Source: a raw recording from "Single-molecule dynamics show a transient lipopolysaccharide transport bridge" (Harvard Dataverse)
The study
The authors label one subunit at a time (LptA, B, C, D or E) in bacteria, inferred to be live Escherichia coli, and follow single molecules by TIRF, which lights only the side of each cell next to the coverslip. These proteins carry LPS from the inner to the outer membrane.

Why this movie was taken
It is one of several recordings of labelled LptB, the cytoplasmic ATPase of the inner-membrane complex, in cells induced with arabinose to express LptC(G153R), a mutant with disrupted binding to LptA; uninduced cells are the control. Yellow to white is LptB (the file name suggests a JF dye; tag and exact dye unknown). Blue is one inverted phase-contrast still taken about 26 s earlier and repeated in every frame, so it cannot show change and may be offset. Shown: the first 150 of 500 frames, 0.10 s apart (0 to 15.2 s), a spot-rich 30.7 µm crop, 0.080 µm per pixel. Smoothed, static background subtracted, fixed contrast, no bleach or drift correction. No stimulus during the movie. Spots can vanish by bleaching, blinking or leaving the lit zone; some may be dye on the glass.

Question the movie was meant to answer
How do single LptB molecules move when LptC(G153R) is expressed, compared with uninduced cells?

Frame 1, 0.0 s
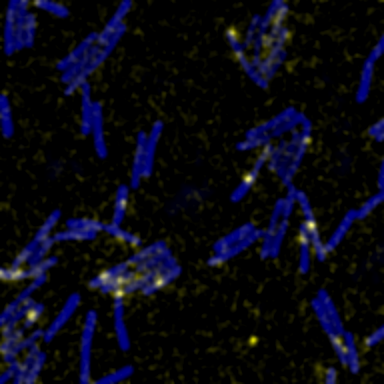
The rods, probably *E. coli*, carry LPS across their envelope with the Lpt machine, and this movie follows its motor. In work elsewhere, paired LptB ATPases sit on the cytoplasmic face of the inner membrane beneath LptF and LptG. ATP binding and hydrolysis drive LPS out of the membrane onto LptC, then along periplasmic LptA to LptD/E in the outer membrane. A completed bridge should tether LptB to the slow-moving outer membrane, while an unbridged complex should be freer to diffuse within the inner membrane. LptC(G153R), which binds LptA poorly, probably competes with any functional LptC for places in the complex, so its expression should leave more LptB mobile. Uninduced cells, not shown here, are the necessary comparison.

At the start, the cells display sparse LptB: one or a few compact spots in some rods, fainter diffuse signal in several clusters, and many rods with no distinct spot. Compact spots probably mark LptB that moves little during one exposure, while faster molecules could contribute to the haze, as could cell background. The brightest may hold more than one labelled LptB. A bright spot on bare glass, away from any cell, is probably stray dye. One frame cannot separate bridged from free complexes; persistence and displacement must do that.

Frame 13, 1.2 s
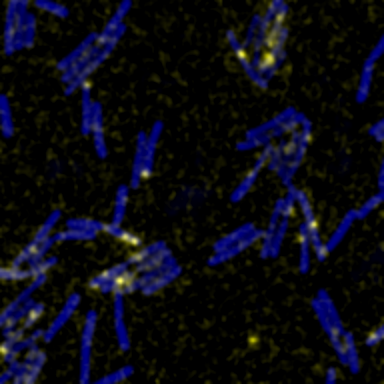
Within about a second, labelled LptB shows at least two behaviours. Some molecules hold their place: one spot at the edge of the large lower cluster stays put from 0.1-0.2 s on, and in the jointed pair on the right one near the upper part of the shorter slim rod does not move measurably, as expected if complexes are bridged to the slow outer membrane, although clusters or dye stuck beneath a cell could also look fixed.

Others are briefer or more mobile. A spot in the arched chain barely shifts for about 0.6 s, then fades, which release, bleaching or blinking could all explain. In the chain's last cell, signal gathers near the pole, then stretches into two adjoining patches, so LptB is either moving along the envelope or a second molecule has arrived. In the V-shaped upper group, a polar spot fades at about 0.9 s as one brightens roughly 1.6 µm along the rod. Both are visible together at 0.9 s, so these are two molecules taking over from one another, not one travelling fast.

The mixture shows that mutant expression has not freed all LptB.

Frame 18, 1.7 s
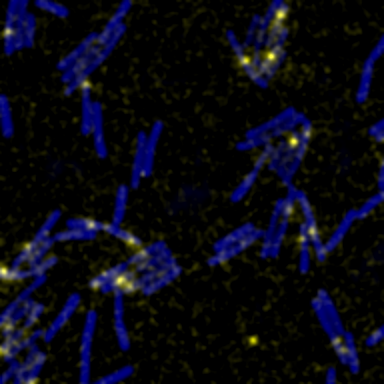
LptB continues to sort into held and wandering molecules. Over half a second, the bright spot at the lower cluster's edge and two in the right arm of the V-shaped group (one there since 1.3 s) stay within about 0.2 µm. They are good candidates for complexes still bridged to the outer membrane, perhaps through functional LptC, though clusters or other anchoring remain possible.

In the arched chain's last cell, the two patches, about 0.8 µm apart, converge into one bright spot by 1.4–1.5 s; signal then stretches and dims closer to the pole. Two mobile LptB molecules wandering through the same stretch of inner membrane would do this, as expected if unbridged. In the jointed pair, one spot reappears about 0.3 µm or more along the rod after blurring at 1.5 s, probably a free step or a replacement.

The spot in the central pair is lost by 1.5 s, while the V's left-arm spot comes and goes. The stray dye flickers without moving, so dimming alone cannot indicate release.

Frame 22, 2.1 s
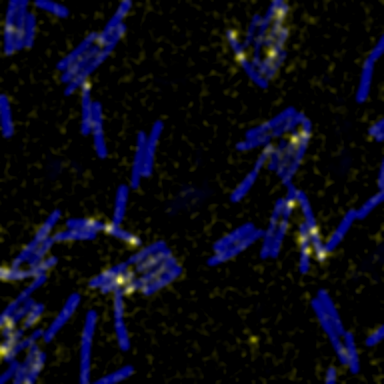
LptB keeps its mix of held and mobile behaviour, and some molecules now show intermediate motion. In the V-shaped group's left arm, one LptB creeps about 0.5 µm along the rod over 0.4 s, as expected for a complex diffusing slowly in the inner membrane rather than pinned to the outer one. At 2.1 s a second spot lights up near that rod's pole, about 2 µm away, while the first is still visible, so at least two molecules share this rod.

In the arrowhead-shaped cluster, one LptB stays within about 0.2 µm while a neighbour shifts roughly 0.3 µm, so whole-field drift cannot explain the difference. The lower cluster's edge spot still holds. In the left slim rod, an LptB that has been visible near the upper end since 0.4 s creeps about 0.5 µm by 2.1 s toward the place where two rod poles meet, another sign of slow membrane diffusion. Held molecules persist despite LptC(G153R), but without the uninduced control their share cannot be judged.

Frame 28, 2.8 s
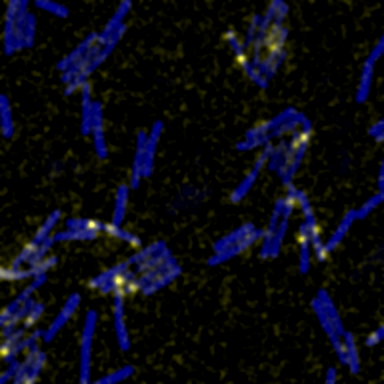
LptB shows signs of switching between motion states, not just sorting into fixed classes. In the left arm of the V-shaped group, the molecule that had crept along the rod now stays within about 0.25 µm for the whole 0.7 s, while the polar spot persists beside it. It may have joined a bridge to the outer membrane, although a chance slow stretch or an unnoticed replacement would look similar. The molecule that had crept toward the meeting point of two rod poles does much the same: it varies in brightness but remains visible, within about 0.3 µm. Capture or simple confinement at the pole would both do this.

The V's right arm suggests the reverse: its long-held spot stays compact until 2.4 s, then gives way to broader signal. Released LptB diffusing within the exposure could do this, but so could bleaching that exposes background haze. The stray dye, bright to 2.4 s, is gone from 2.6 s onward, so dye loss needs no release.

The lower cluster's edge spot remains held.

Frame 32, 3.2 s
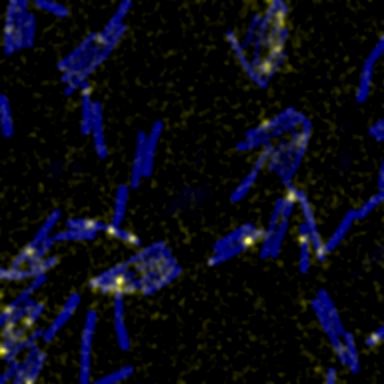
LptB in neighbouring positions now behaves differently, even within one cell. In the arched chain's last cell, the spot at the cell junction stays within about 0.2 µm, while the one near the far pole creeps inward by roughly 0.3-0.4 µm over 0.4 s. This fits a bridged complex beside an unbridged one diffusing in the inner membrane, although so short a run cannot prove either state.

In the large lower cluster, the edge spot still holds, but its neighbour, bright at 2.9 s, spreads and fades by 3.2 s, suggesting either mobile LptB or bleaching beside a tethered complex or cluster. The V's right arm briefly regains a compact spot, then shows several patches along the rod, as mobile molecules would.

The V's left-arm pair fades by 3.2 s, so the possible capture there cannot be tested further. A bright spot emerges in the short cluster beside the slim rods at 3.1-3.2 s, probably LptB slowing, unblinking or entering the lit zone.

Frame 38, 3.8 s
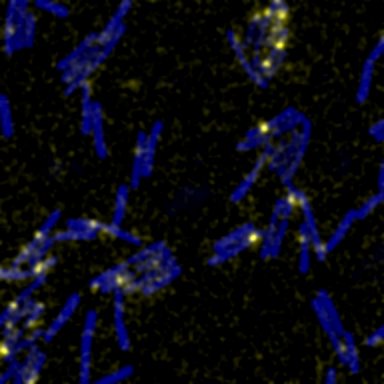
LptB slows after moving in one place and holds in others. In the short cluster beside the slim rods, the bright molecule creeps about 0.45 µm toward one rod end between 3.2 and 3.8 s, covering less ground in the last 0.2 s. Slow diffusion in the inner membrane fits the motion, and the slowing could mark capture by a bridge, though the rod's end or a chance pause would also slow it.

In the arrowhead cluster, an LptB spot brightens from 3.5 s while barely shifting, probably as a molecule slows, unblinks or joins another. The spot where two poles meet continues to hold, still within about 0.4 µm after more than a second there.

The V's left-arm pair was not finished at 3.2 s: spots reappear near the pole by 3.4 s and about 2.5 µm away by 3.5 s, suggesting blinking or new arrivals. The arched chain's last cell loses both compact spots by 3.6 s, leaving its contrast untestable, while its neighbour's spot holds. The lower cluster's edge spot holds but dims at 3.8 s.

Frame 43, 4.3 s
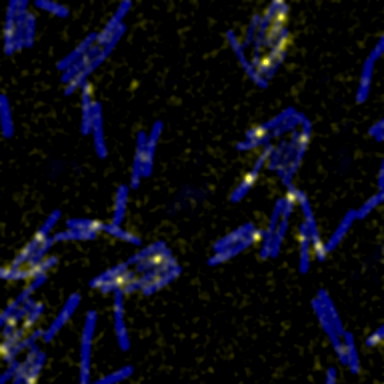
LptB now shows both halves of a bind-and-release cycle in one small group, though neither is proven. In the arrowhead cluster, the molecule that had brightened in place stays nearly still until 4.0-4.1 s, dims, then moves about 0.5 µm along its rod by 4.3 s, as a complex would if its bridge came apart and left it free in the inner membrane. In the cluster's thin tail cell, drawn-out haze at 4.0-4.1 s gives way at 4.2 s to a compact spot that brightens while staying within about 0.1-0.2 µm, suggesting mobile LptB being caught, or a dye unblinking.

Holding remains common: in the short cluster, the molecule that had crept now stays within about 0.2 µm near its rod end, which strengthens the case for capture without excluding confinement at the pole. The spot where two poles meet also holds. The lower cluster's edge spot recovers, so its 3.8 s dimming was not loss, and a second, interior spot holds from 3.9 s.

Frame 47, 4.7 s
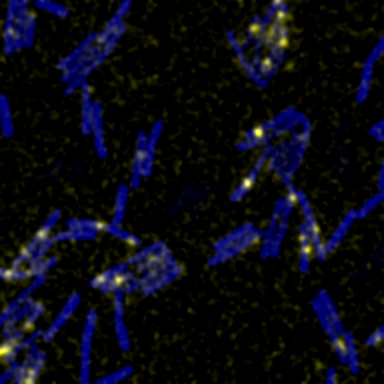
LptB motion looks less settled in the arrowhead cluster than the earlier bind-and-release reading implied. The tail cell's molecule, which I suggested had been caught, creeps about 0.35 µm along its rod toward the free pole. That looks like slow diffusion in the inner membrane, or at most loose confinement, rather than a firm bridge. Its neighbour, which had seemed released, stays within about 0.1 µm after its move, dimming and recovering in place. Brief release and recapture would do this, but so would replacement by a different LptB.

Two held molecules go nearly dark within one frame. The short cluster's, followed since 3.1 s, and the one along the arrowhead's opposite side are both compact at 4.6 s and almost gone at 4.7 s without visible displacement. Bleaching or blinking probably explains this, though fast release remains possible, so visible dwell times underestimate binding. In the slim rods below the pole junction, LptB signal redistributes by up to about 1 µm around one spot in the shorter rod that stays fixed, so mobile or exchanging molecules sit beside a held one. The lower cluster's edge spot still holds.

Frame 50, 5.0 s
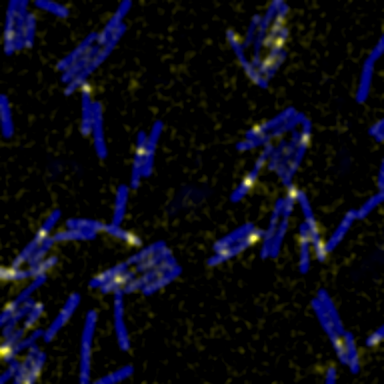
LptB now shows more directly that losing a spot need not mean losing a complex. The short cluster's spot and the one along the arrowhead's opposite side, both nearly gone at 4.7 s, are compact again by 4.8-5.0 s, each within about 0.25 µm of where it was. Blinking of retained molecules fits best, though rapid exchange could look alike. The lower cluster's edge spot also dims at 4.8 s and recovers in place, and a spot brightens in one rod of the central pair at 4.8-5.0 s.

In the arrowhead's tail cell, the molecule that had crept now stays within about 0.15 µm, as expected if it is confined or bridged, while its neighbour shifts roughly 0.3 µm and dims. Near the V's base, an LptB spot stays put until 4.9 s, then smears along its rod at 5.0 s, suggesting release into the inner membrane, or bleaching that exposes other mobile LptB.

In the arched chain, the junction spot vanishes as signal strengthens about 2.7 µm away near the far pole. Both are visible at 4.7 s, so these are separate molecules.

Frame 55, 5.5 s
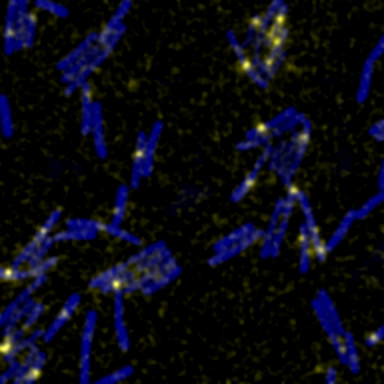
LptB behaves differently from one complex to the next within the arrowhead cluster. The molecule on its upper edge creeps about 0.4 µm along the rod over 0.5 s, as slow diffusion in the inner membrane would allow. The one on the opposite side stays within about 0.15 µm, as expected if it is bridged. The tail-cell molecule also holds, though it dims by 5.5 s.

The lower cluster's edge molecule, held for most of the movie, shifts about 0.3 µm after 5.3 s. Its tether may be loosening, but a swap or localization error remains possible.

The central-pair spot nearly vanishes at 5.4 s and returns in place at 5.5 s, again favouring blinking. The short cluster's spot, followed with one dark frame since 3.1 s, fades by 5.4 s without moving far, so bleaching is as likely as release. In the V's left arm, the polar spot fades before another lights up about 2 µm away at 5.2-5.3 s and stays, probably a different molecule.

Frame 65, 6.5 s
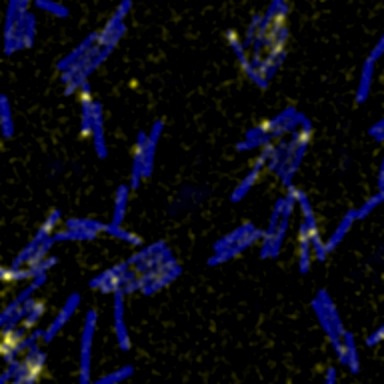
LptB tethering looks longer-lived than its light. In the V's left arm, one molecule stays compact within about 0.2 µm from 5.5 to 6.3 s, as expected if bridged to the outer membrane, then is gone at 6.5 s. The polar spot about 2.5 µm away was already visible beside it from 5.7 s, so they are separate molecules, and the loss could be bleaching, blinking or quick release.

The arrowhead's tail-cell LptB likewise holds until 5.8 s and disappears by 6.0 s without moving first, ending a visible stay of about 1.7 s, whereas the opposite-side molecule dims and recovers in place. The lower cluster's edge molecule flickers but moves no farther, which weakens my suggestion of a loosening tether.

In the slim rods below the pole junction, the shorter rod's upper LptB stays fixed throughout, while other spots 1 µm or more away come and go, as mobile, exchanging or blinking molecules would. The pole-junction spot holds until 6.3 s, then dims. A faint bare-glass spot brightens at 6.5 s, again showing that dye can flare without any binding.

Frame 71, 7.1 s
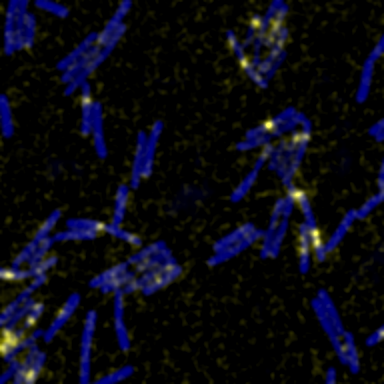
LptB on the arrowhead's opposite side gains a close neighbour. The long-held molecule is still compact at 6.9 s when a second spot appears about 0.7-0.8 µm sideways, and both are visible again at 7.1 s. These are therefore two molecules, and the drawn-out signal gives no evidence that a bridge came apart. The upper-edge molecule, which crept earlier, now holds within about 0.1-0.2 µm from 6.6 s.

In the V-shaped group, an LptB appears at an inner rod's pole at 6.8 s and moves inward by about 0.5 µm by 7.1 s, consistent with an unbridged complex diffusing in the inner membrane.

The pole-junction spot rebrightens in place, favouring blinking or rebinding there. In the right-hand slim rod, two LptB spots 0.75-1 µm apart coexist from 6.8 s, beside the shorter rod's fixed molecule, so several molecules share these rods. The lower cluster's edge spot flickers on and off and is dark from 7.0 s.

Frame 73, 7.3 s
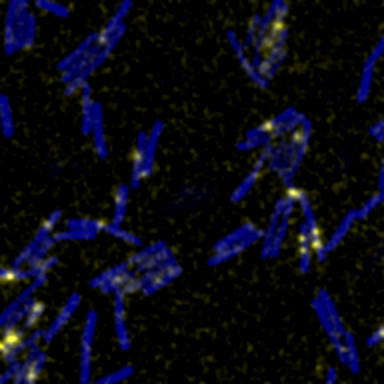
LptB's visible population turns over sharply in the V-shaped group. Both compact spots in its left arm disappear between 7.1 and 7.2 s without moving first, and the inner-rod molecule I read as diffusing fades to weak haze, ending that track. A right-arm spot brightens in the same frame and stays at 7.3 s, so local loss of illumination or focus is unlikely. Bleaching, blinking or fast release could each explain the losses.

In the arrowhead cluster, the opposite side's long-held molecule goes dark without moving, and the neighbour that had joined it, about 0.7 µm inward, is the compact spot left at 7.3 s. One LptB has thus taken over the signal from another. The upper-edge molecule holds but dims.

Below, the pole-junction spot stays within about 0.25 µm, the right slim rod keeps its two spots, and in the shorter rod the fixed molecule has a companion about 0.9 µm along. These slim rods thus hold several relatively immobile LptB molecules, at least briefly, despite LptC(G153R).

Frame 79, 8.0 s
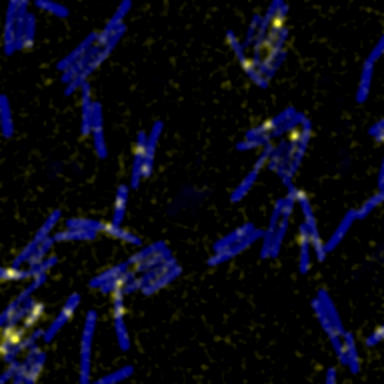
LptB at the pole junction turns out to be at least two molecules. The elongated signal resolves into spots about 0.7 µm apart, clearest at 7.7–7.8 s, then only the one over the right rod's pole remains, dimmer, at 8.0 s. Some of the stability and rebrightening I credited to one complex there was therefore probably two taking turns.

In the right slim rod, two LptB spots close from about 1 to 0.6 µm by 7.5 s, leaving a single spot from 7.7 s. Unbridged complexes diffusing in the inner membrane would do this, so my last note called these molecules immobile too readily; the shorter rod's upper one does stay fixed.

In the arrowhead cluster, the upper-edge molecule and the newer opposite-side one hold within about 0.2-0.3 µm while flickering, which favours bridged, blinking complexes. The lower cluster's edge spot, dark for about half a second, relights close to its old site from 7.5 s, so a retained LptB can outlast a gap in its light, unless another took its place. In the V's left arm, a spot returns at 7.9–8.0 s about 2.5 µm from the pole, near the earlier site, so that loss may have been blinking.

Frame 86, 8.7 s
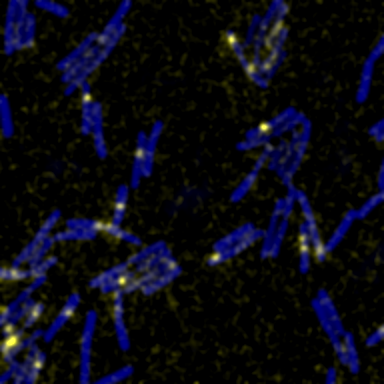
LptB held in the arrowhead cluster ends its run without showing release: the molecule that took over on the opposite side stays within about 0.3 µm through 8.4 s, then is absent from 8.5 to 8.7 s, so bleaching, a longer blink or fast release all fit. The upper-edge molecule shifts about 0.3-0.4 µm, so I leaned too firmly on bridging for it; loose confinement or slow diffusion in the inner membrane fits as well.

In the V's left arm, one LptB creeps about 0.4 µm toward the base while another lights up at the pole by 8.4 s. In the right slim rod, a spot at 8.1-8.2 s gives way to one about 1 µm farther along, with both faintly present at 8.3 s, so this is a handover between molecules. The new one then creeps about 0.3 µm toward the pole.

At the arched chain's junction, two spots about 1.5 µm apart coexist at 8.6 s, and in the thin cell below the lower cluster two about 1.3 µm apart coexist until 8.4 s, so several LptB molecules occupy each region. The lower cluster's edge spot persists.

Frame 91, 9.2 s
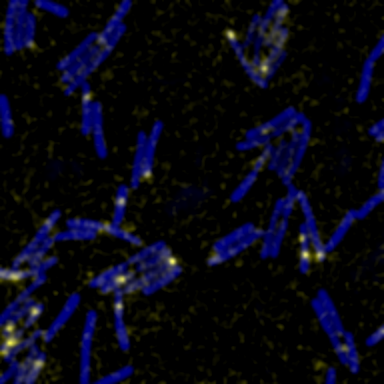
LptB shows both fresh holding and loss in place over this half second. In the arrowhead cluster, the upper-edge molecule stays within about 0.2 µm to 9.1 s, then nearly vanishes without moving. The new shift I noted did not continue, so bridging or confinement regains weight. Bleaching or blinking fits the loss best.

At the far end of the lower cluster, an LptB spot sharpens by 8.9 s and stays nearly fixed to 9.2 s. A mobile complex may have been caught, but a dye could have unblinked instead. The thin cell below keeps the lower of its earlier two spots, now within about 0.25 µm. In the central pair, the left rod's spot is gone while the right rod's, about 1.6 µm away, relights near the place where it was visible beside the first until 8.5 s, so these are different molecules and one of them blinks.

In the shorter slim rod, elongated signal resolves into two LptB spots about 1.3 µm apart. The upper one stays fixed, while the one nearer the pole creeps about 0.3 µm from 9.0 to 9.2 s, as slow diffusion in the inner membrane would allow; the adjacent rod's polar spot holds.

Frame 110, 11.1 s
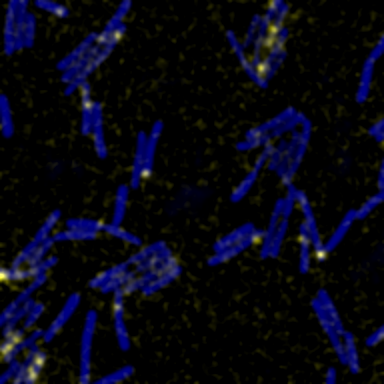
LptB that looked caught is now seen to wander. In the thin cell below the large lower cluster, the molecule I thought was holding creeps about 0.6 µm along the rod by 9.8-10.2 s, then drifts back most of that distance by 11.1 s. Slow diffusion of an unbridged complex in the inner membrane fits better than a firm bridge, though its brief brightening could include a second LptB.

In the V's right arm, a bright spot similarly creeps about 0.8 µm toward the tip from 9.5 to 11.1 s. By contrast, the central-pair spot stays within about 0.15 µm throughout, and the shorter slim rod's upper spot does not move measurably, as expected for a bridged complex or cluster.

The lower cluster's edge spot dims and shifts about 0.3 µm at 9.7-9.8 s, then is lost to haze from 9.9 s, ending nearly 10 s near one site. Bleaching, a long blink or release could each explain this. The arrowhead's upper-edge spot reappears at 9.3-9.9 s, so its earlier loss was probably a blink, then fades again. A spot lights up at the short cluster's end from 10.6 s, about 0.2 µm from the site held there earlier, either the same LptB unblinking or a new arrival.

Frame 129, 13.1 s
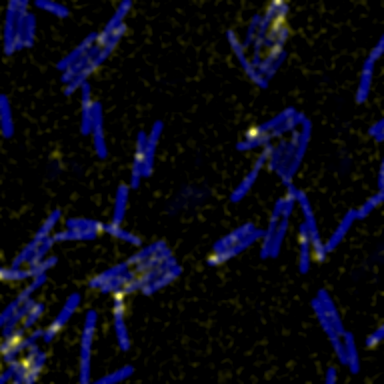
LptB still includes complexes that hold for a second or more, while other sites exchange their visible molecules. In the shorter slim rod, the upper spot remains where it has been since the first frame, 13 s ago, with a scatter of only about 0.06 µm, scarcely more than dye stuck to bare glass. A firmly bridged complex would look like this, but so would a dye fixed beneath the cell. On the arrowhead's upper edge, a bright LptB appears by 12.0 s, shifts roughly 0.5 µm by 12.4 s, then stays within about 0.2 µm. That fits slow diffusion followed by capture, or simple confinement.

In the central pair, the long-held spot fades in place by 11.7 s. Another appears in the neighbouring rod by 12.8 s, about 1.3 µm away, so it is probably a different molecule.

At the arched chain's junction, two LptB spots 1.3 µm apart coexist at 12.0 s, then appear alternately, favouring blinking over hopping. In the thin cell below the lower cluster, two patches about 1 µm apart from 11.8 s suggest that the wandering I assigned to one molecule may have involved two. A stray dye on bare glass also switches on, then dims, without binding.

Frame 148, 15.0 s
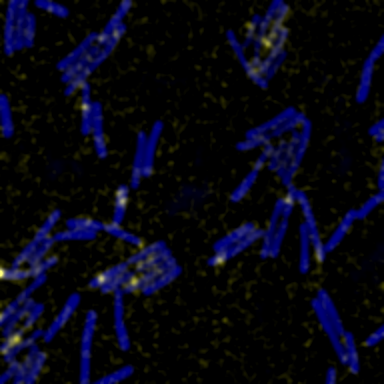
LptB ends this stretch with its long holds stopping in place, while other molecules still wander. The shorter slim rod's spot, fixed and lit in every frame since the start, drops to background in one step after 14.2 s. A single dye bleaching fits so abrupt a loss, which would leave the complex, or stuck dye, still there unseen. On the arrowhead's upper edge, the molecule that stopped at 12.4 s stays within about 0.3 µm for over 2 s, strengthening capture over a chance pause, then dims from 14.5 s and is gone by 15.0 s. The left central-pair molecule is lost likewise. Bleaching or blinking fits best, but fast release is possible.

At the pole junction, a bright LptB shifts about 0.6 µm between 13.7 and 14.4 s, then holds to 15.0 s, another candidate for capture, or confinement near the pole. At the lower cluster's tip, one holds within about 0.2 µm from 13.7 s.

By contrast, LptB in the arched chain creeps about 0.7 µm away from the junction between 14.0 and 14.7 s, and signal in the rod above spreads and shifts by nearly 1 µm, as unbridged complexes would, though swaps remain possible. Held and mobile LptB thus coexist despite LptC(G153R).

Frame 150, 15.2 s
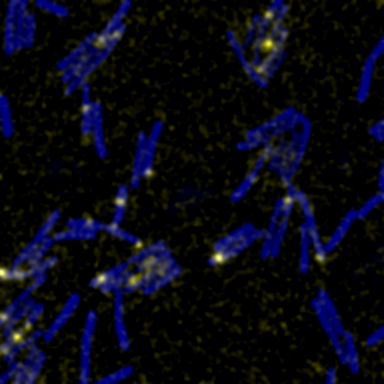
LptB ends the shown stretch still mixed, with the clearest molecules holding while others flicker or appear. At the pole junction and the lower cluster's tip, LptB moves less than about 0.2 µm, extending those stays to roughly 0.8 and 1.5 s, as expected if bridged to the outer membrane or confined. The short cluster's end spot and one in the V-shaped group brighten with little displacement, so a blinking dye, slowing or a second molecule fits better than travel.

In the rod above the arched chain, the spread signal becomes one compact spot by 15.1 s and remains so at 15.2 s. A mobile LptB may have slowed, or one of two may have gone dark, which weakens my purely diffusive reading there. The lower cluster's interior spot fades and returns in place, favouring blinking over release.

LptC(G153R) expression thus leaves some LptB apparently held; whether it frees a larger share needs tracked displacements from uninduced cells.

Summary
The rods, probably *E. coli*, use LptB ATPases to power LPS transport across the envelope. In work elsewhere, LptB sits beneath LptF/G, and LptC joins it to an LptA bridge reaching LptD/E in the outer membrane (PMC8727689). A bridged LptB should be nearly fixed, and an unbridged one should wander in the inner membrane.

Both behaviours appeared throughout. The most persistent spot, in the shorter slim rod, stayed lit and fixed from the first frame to 14.2 s, with a scatter of about 0.06 µm, then went dark in one step. LptB at the large lower cluster's edge stayed near one site to about 9.8 s, shifting about 0.3 µm after 5.3 s and going dark for about half a second from 7.0 s. The central pair held a blinking spot in its left rod (about 3.8–8.8 s) and another in its right rod (from about 7.2 s, with a gap near 8.7 s, to about 11.5 s). Elsewhere, LptB crept 0.3–0.9 µm over fractions of a second to seconds, as in the V-shaped group's left arm (1.7–2.1 s) and right arm (9.5–11.1 s) and the arched chain (14.0–14.7 s). Some molecules moved and then slowed, as at the arrowhead's upper edge around 12.4 s. Many holds ended in place, several signals returned there, and several apparent jumps were two molecules visible together, so blinking and exchange often hid how long LptB stayed. The mixture persisted to 15.2 s. Compact spots became about 30% fewer in the last 5 s, as bleaching would cause, with no clear rise in mobility.

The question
Partly. With LptC(G153R) expressed, LptB ranges from fixed to slowly mobile, so mutant expression has not visibly mobilized all of it. Some complexes may still bridge through functional LptC, but clusters, polar confinement or stuck dye could also look fixed; the slim-rod spot moves scarcely more than dye on bare glass. Confinement need not mean an Lpt bridge either: another inner-membrane protein, TonB, was found confined to about 0.27 µm in *E. coli* (PMC5147803).

Whether the mutant frees a larger share is not settled by this movie alone. A rough comparison of bright spots that could be followed for 0.5 s gives no sign that it does: 51–63% moved less than 0.25 µm in four induced crops, against 53% and 39% in two uninduced ones. This is weak evidence. The crops were chosen for being rich in spots, they differ in density and day, tracks are few, and fast molecules are lost in the haze, so the mobile share is not measured. Whole-field tracking of displacements in both conditions, with faster exposures, is needed.

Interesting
1. LptB may switch states within one track. It moved and then slowed in the short cluster (3.2–4.6 s) and at the arrowhead's upper edge (12.0–14 s), which could be bridge capture. Confidence is low to moderate, because confinement or swaps could mimic it. State-switching analysis of sparser, longer tracks could test this, with simultaneous imaging of LptD.

2. Some sites light up repeatedly. The arrowhead's tail-cell site is bright at 0.0 and 5.5 s, the short cluster's end was lit at 3.1–5.3 s and again, within about 0.25 µm, from 10.6 to 12.4 s, and the right slim rod's pole has signal at 3.2, 5.5, 8.7 and 15.2 s. These could be lasting transport sites, blinking molecules or places where the geometry collects signal. Recurrence is fairly clear, its cause uncertain. Localization maps compared with fixed cells and randomized positions would help.

3. LptB signal differs between cells: several isolated rods show no distinct spot in the sampled frames, while clusters hold haze and spots. Labelling, illumination, overlap or uneven LptB abundance could explain this. Confidence in a biological cause is low. Saturating labelling with a per-cell expression reporter, in separated cells, could test it.

